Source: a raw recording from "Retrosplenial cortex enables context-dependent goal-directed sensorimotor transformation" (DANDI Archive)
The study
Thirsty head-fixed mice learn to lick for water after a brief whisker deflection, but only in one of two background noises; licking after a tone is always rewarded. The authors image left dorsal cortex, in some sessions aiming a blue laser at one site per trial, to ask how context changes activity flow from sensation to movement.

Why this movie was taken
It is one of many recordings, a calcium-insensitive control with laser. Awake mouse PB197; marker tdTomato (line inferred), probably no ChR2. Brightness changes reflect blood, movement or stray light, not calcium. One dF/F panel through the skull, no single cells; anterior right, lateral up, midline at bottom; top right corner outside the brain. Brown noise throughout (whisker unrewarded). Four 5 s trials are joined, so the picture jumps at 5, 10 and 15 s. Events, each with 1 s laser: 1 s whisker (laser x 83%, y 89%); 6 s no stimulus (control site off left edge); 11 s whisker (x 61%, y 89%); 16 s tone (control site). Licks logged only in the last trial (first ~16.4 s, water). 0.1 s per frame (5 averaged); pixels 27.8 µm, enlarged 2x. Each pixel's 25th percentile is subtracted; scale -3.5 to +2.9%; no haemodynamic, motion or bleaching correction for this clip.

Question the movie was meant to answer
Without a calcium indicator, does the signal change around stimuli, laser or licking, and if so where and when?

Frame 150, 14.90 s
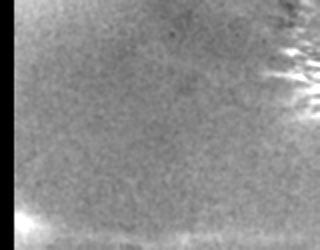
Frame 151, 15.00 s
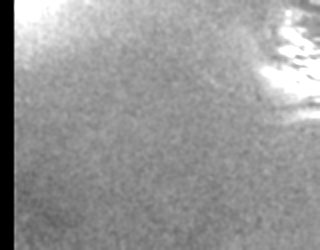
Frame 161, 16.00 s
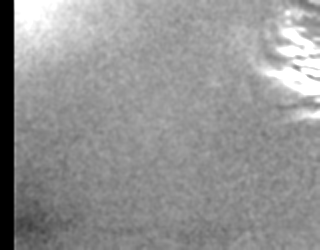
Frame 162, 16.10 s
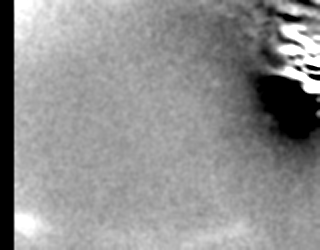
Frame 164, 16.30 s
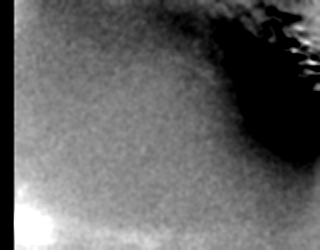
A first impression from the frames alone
Border darkens and midline brightens before the first logged lick. Seen: between 16.0 and 16.1 s the border turns deeply dark while the midline strip and posterior corner brighten. The darkness grows greatly by 16.3 s, before or at the lick logged near 16.4 s. Earlier notes report the same pair in three rewarded lick trials of another tdTomato mouse. Inference: a preparatory face, jaw or body movement shades or displaces the border while midline veins lose blood, or the whole brain tilts. With a calcium indicator this would resemble a frontal decrease after the tone. One lick trial here.

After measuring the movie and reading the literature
Movement-like brightness pattern precedes the first logged lick
In all four lick trials examined, from two mice thought to carry a fluorescent protein that cannot report nerve-cell activity, the front edge of the imaged brain darkened and the midline brightened within 0.2 s of the cue, 0.2-0.8 s before the first logged lick; movement is the likely cause but was not recorded here.

What could not be tested comes first. There was no face video, no missed tone trial and no raw frames, so movement as the cause is inferred, and neither tilt nor shift of the brain was measured (registration failed). The claim covers four lick trials in two mice, two after tones and two after whisker deflections.

The animal hears a tone; its first lick is logged some 0.4 s later. The frame at the tone is flat. In the next, 0.1 s on, the anterior-lateral border is down 3.9%, the midline strip up 1.5% and the posterior corner up 2.9%. The marker is inferred to be tdTomato, so calcium should not contribute. Three lick trials of PB195 give the same map, in both directions of comparison (r 0.90-0.92). First logged licks fall at 0.4, 0.6, 0.7 and 0.9 s, yet 4 of 4 steps begin in the 0.1 s frame. Timing follows the cue better than the logged lick, though the lick detector may itself be late.

None of eight lick-free onsets in the laser movies shows the step at even a quarter of the size; one whisker trial has a brief weak version. But the pattern is not specific to licking. In 765 lick-free windows seven reach half size, about four episodes, all in rec_16214334; that at 11.25 s reaches 0.86, in a no-stimulus trial, with the last stimulus at 2.9 s. The simplest common cause is a movement that often becomes a lick, or is a lick below the detector.

The mechanism is less certain still. In PB195 Y-shaped midline vessels brighten with a single-signed profile, which suits less blood or a depth change. The region outside the brain also darkens, and border and midline often change separately, which speaks against one rigid cause. The one calcium movie shows it in 0 of 3 lick trials, so the reader's prediction of an apparent frontal decrease there is not supported.

Could processing make it? The event is mid-trial, a second from the splice. Subtracting each pixel's percentile cannot create a time step. Averaging five raw frames blurs onset by up to 0.1 s. Division by a small baseline may enlarge change at the dim border, and clipping hides later amplitudes.

The source paper times reactions from the jaw and says indicator dynamics were absent in control mice; its control figure may show the pattern, but its caption does not mention it. PMC8285666 is the nearest result opened: midline and frontal positive signals in tdTomato mice. PMC12119086 names licking among the strongest drivers of brain movement. What is left as new is the paired map and its early timing, a modest new case of a known confound.

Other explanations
1. Pure rigid lateral image shift, 15%: against, broad single-signed midline hump and diffuse border; for, texture outside the brain changes. Not excluded without raw frames. 2. Skin, whisker or face shading at the border, with the midline change separate, 25%: for, the region outside the brain darkens from +0.3 s and the two parts often dissociate; against, in 4 of 4 lick trials both start in the same frame at opposite ends of the field. 3. Sensory response to cue independent of movement, 8%: for, fixed delay from the cue; against, 0 of 4 whisker trials without lick in the laser movies show it at full size. One of these 4 (rec_16214284, 6.1 s) has a weak brief version, frame slope 0.34 at +0.1 s, 0.09 at +0.2 s, and one reverses (-0.43). For tones untested: no missed tone trial. 4. Laser light or heat, 3%: 0 of 8 lick-free laser onsets reproduce it. 5. Neurovascular response, 5%: too early for the first step; may add to the later darkening. 6. Splice, averaging or scaling, <1% for existence of the step: see the full report. Probabilities of 1 and 2 are ways movement could act and overlap with the main explanation.

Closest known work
Nearest: PMC8285666 (opened; Esmaeili et al. 2021): seven tdTomato mice in a whisker delayed-lick task had 'some positive intrinsic optical signals ... in midline and frontal regions', smaller than in RCaMP mice. Same: marker, task family, midline brightening. Differs: frontal sign positive; no dark border and no timing before a first lick in the passages read. Left as new: the paired dark-border/bright-midline map and its start within 0.2 s of the cue in 4 of 4 lick trials. It also reports a true orofacial suppression confirmed by spiking, so a frontal decrease is not always artefact. PMC12119086 (opened): GFP changes near 1% at locomotion onset tied to vessels, sagittal sinus suspected near midline; names locomotion, chewing and licking as the strongest drivers of brain movement from experience; differs: no such paired map, no lick alignment. PMC4466257 (opened): veins link the front of the sagittal sinus with superficial temporal and facial veins; anatomy only. PMC9518861 (abstract only): motion artefacts in activity-independent fluorophores. PMC13313688 (opened): source.

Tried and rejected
Registration of high-passed frames: recovers a synthetic 1-pixel shift (-0.95, -0.9) but post-event frames decorrelate, so displacement is unmeasured, not shown. Whole-trial border-midline correlation: inconsistent, -0.88 to +0.74. jRGECO1a movie as replicate: 0 of 3, border brightens at +0.1 s; calcium and laser effects dominate, so it is not a clean test, but it does not support the reader's 'frontal decrease' in indicator mice. rec_16214337 for stimulus timing: not used, timing uncertain. Laser: rejected by 8 lick-free laser onsets.

